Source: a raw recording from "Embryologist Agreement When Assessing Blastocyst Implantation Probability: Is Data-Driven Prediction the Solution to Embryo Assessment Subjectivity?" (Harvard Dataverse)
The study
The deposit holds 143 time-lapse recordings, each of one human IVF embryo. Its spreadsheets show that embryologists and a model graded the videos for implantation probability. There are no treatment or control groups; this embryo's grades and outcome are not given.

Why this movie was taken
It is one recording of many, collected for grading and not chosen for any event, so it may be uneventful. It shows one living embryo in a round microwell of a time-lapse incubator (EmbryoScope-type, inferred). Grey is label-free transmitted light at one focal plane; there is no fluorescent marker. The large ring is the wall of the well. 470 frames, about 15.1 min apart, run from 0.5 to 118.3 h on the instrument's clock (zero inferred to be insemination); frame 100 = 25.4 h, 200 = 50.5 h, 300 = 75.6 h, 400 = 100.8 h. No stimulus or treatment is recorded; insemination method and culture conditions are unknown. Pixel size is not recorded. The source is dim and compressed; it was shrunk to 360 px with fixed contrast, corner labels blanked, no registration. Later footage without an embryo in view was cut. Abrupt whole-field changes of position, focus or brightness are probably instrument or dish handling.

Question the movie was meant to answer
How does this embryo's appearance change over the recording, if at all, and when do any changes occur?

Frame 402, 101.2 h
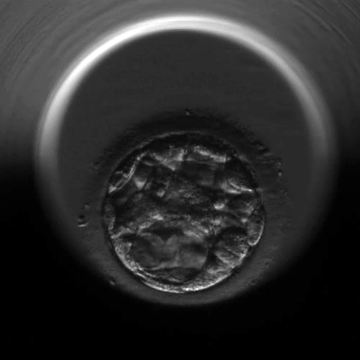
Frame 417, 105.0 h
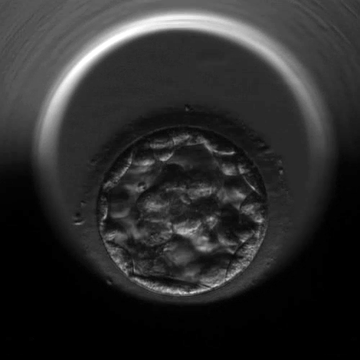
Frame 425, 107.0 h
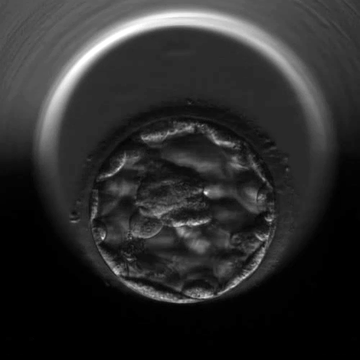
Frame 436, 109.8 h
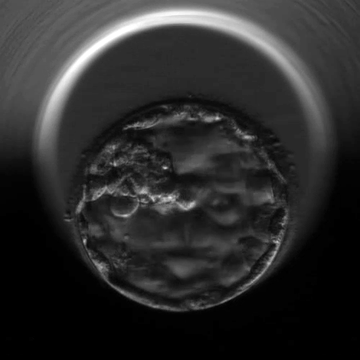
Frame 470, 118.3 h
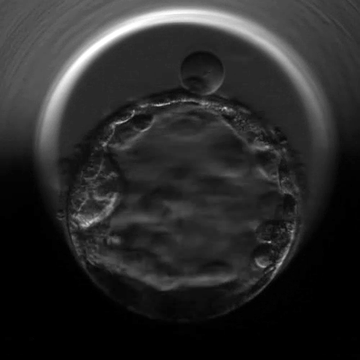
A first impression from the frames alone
A smooth sphere emerges through or from the zona while nearly all of the embryo stays inside. Frames: a projection seen from 111.8 h becomes a clean sphere by 114.8 h. At 118.3 h it has a sharp outline and a darker crescent near its base, and no neck is resolved. The zona beneath looks continuous in this plane. Established: expanding blastocysts can herniate through small zona openings, including ICSI or biopsy tracks. Inference: this is a trophectoderm bleb or herniated cell. The small rounded body and granular clump trapped under the same zona sector since about 79 h make an extruded excluded cell a second candidate.

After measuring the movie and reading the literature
Embryo pushes a bubble through its shell
As this human embryo swelled on day 5, a smooth ball about a sixth of its width appeared on the outside of its shell over roughly three hours, most likely a bit of its outer cell layer squeezed through a tiny hole, an event already described in embryos made by sperm injection.

What could not be tested comes first: there are no other focal planes, no stain and no laboratory record, so neither the contents of the sphere nor the cause of the hole is shown. No neck is resolved in the main movie.

A human blastocyst must thin and break its shell, the zona pellucida, to hatch. Here a small smooth sphere appears outside the shell while the embryo remains within it. The zona outline is clean until about 111 h. A smudge touches it at 111.5 h, irregular projections follow, and by 114.8 h there is a round body that stays to the end. Its fitted radius is 16.5 px at 114.0 h, about 20.5 by 115.3 h and 20-21 afterwards; the same fit scores much lower in empty frames. The sector where it sits fills with signal more than its neighbour, though that sector gave false values earlier, up to 631 pixels at one frame. The movie is one compressed focal plane, so a change of focus could produce some of the apparent early growth; it would not easily produce a persistent sharp sphere where nothing had been seen. A single plane could also hide a neck or zona gap. Averaging or excerpting is not a concern, because every source frame in this span is kept.

The other movies show what the main movie cannot. Of four embryos, the three that expanded have such a sphere and the one that hardly expanded does not. In one of the three, RXQO_1487, the passage is visible: a faint radial line across the zona, then a knob on a thin stalk that swells and stays tethered. In UXSC_286 a bleb appears within one 15-minute step and later changes extent. Moving debris also exists in that movie.

Herniation of trophectoderm through a small opening is therefore the best reading, inferred for the main embryo. A sperm-injection track is the likeliest opening but only moderately so. For it: four of four oocytes lack cumulus at about half an hour, and RXQO carries early marks on the exit side. Against it: no track was found in the main movie or UXSC, and the angle between polar body and exit, read by eye, is about 80, 60 and 110 degrees or more, which is no real support. A cell excluded at compaction, expelled by the same route, remains possible.

The dataset record does not mention the event; the article was not found. A human time-lapse paper already notes herniation of one or a few trophectoderm cells and cites Inoue et al. 2019 for a small slit in ICSI blastocysts. Mouse work with small holes shows cells emerging then stalling, and entrapment. This adds one clear example and nothing new in kind.

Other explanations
1. Excluded cell or fragment trapped under the same sector and extruded through the hole: about 9%. For: bodies lay there from about 79-94 h in the supplied sheets and a cell at f350. Against: by f436-450 a trophectoderm layer lines that wall. It needs the same hole and is not excluded.
2. Acellular or fluid bleb, or a natural or sperm-made gap rather than an ICSI track: not separable in these images; counted within the 80%.
3. Drifting debris or a bubble settling on the embryo: about 4%. UXSC contains a moving dark body outside the zona, so such debris exists. Against: gradual appearance from contact in the main movie, no incoming object. The jump in UXSC (absent f449, present f450) is too fast at this sampling to argue against arrival by itself; there the later tethered look is the evidence.
4. Focus artefact: about 5%. Blurred early projections mean part of the apparent growth at f443-455 may be focus. Against: no defocused shadow before f442; radius still rises 19 to 20.5 px as the rim sharpens, though that is close to fit error.
5. Assisted hatching or biopsy hole: about 2%, not recorded; no wide gap seen, and not every frame was checked for handling.

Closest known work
Nearest opened: PMC8933899 (passages), human EmbryoScope blastocysts: first signs of hatching seen as herniation of one or a few trophectoderm cells while expansion continues, without assisted hatching or biopsy; it reports that Inoue et al. 2019 (J Assist Reprod Genet) saw a small zona slit in some ICSI blastocysts resulting in herniation of some trophectoderm cells. Same: essentially this finding. Differs: no single-embryo description. Inoue itself was not opened. Left as new: nothing but one more example.
PMC7015891 (passages opened), mouse: introduction cites two hatching patterns in IVF and ICSI embryos, one being small trophectoderm projections penetrating the zona; secondary citation.
PMC5911372 (passages opened), mouse parthenotes: a breach of about 5 um let out a small mass of cells which then stopped while the embryo hatched elsewhere. Differs in species and drilled hole.
PMC3606362 (passages opened), mouse: 10 um laser holes give early hatching and more entrapment.
PMC5760060 (passages opened), human PGD: herniation through made holes, with inner cell mass incarceration studied.
PMC12401136 (abstract only): usual needle-to-polar-body geometry, bovine piezo-ICSI.

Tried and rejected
Unconstrained Hough detection locked on to texture in several frames and was replaced by an arc-gradient fit. A search for a puncture track at the main site in early frames found only the known surface speck, and none at the UXSC site; the same views show marks in RXQO. Polar-body angle as a test of ICSI: about 80, 60 and 110 or more degrees by eye in three movies, not informative. The outer-circle fit was too noisy to time sphere growth against expansion rate; the narrowing after f460 cannot be assigned to leakage, and the sphere did not shrink with it. Bleb size in UXSC and RXQO was judged by eye only, RXQO's against the bright well wall; no test was made of whether it follows RXQO's collapse.

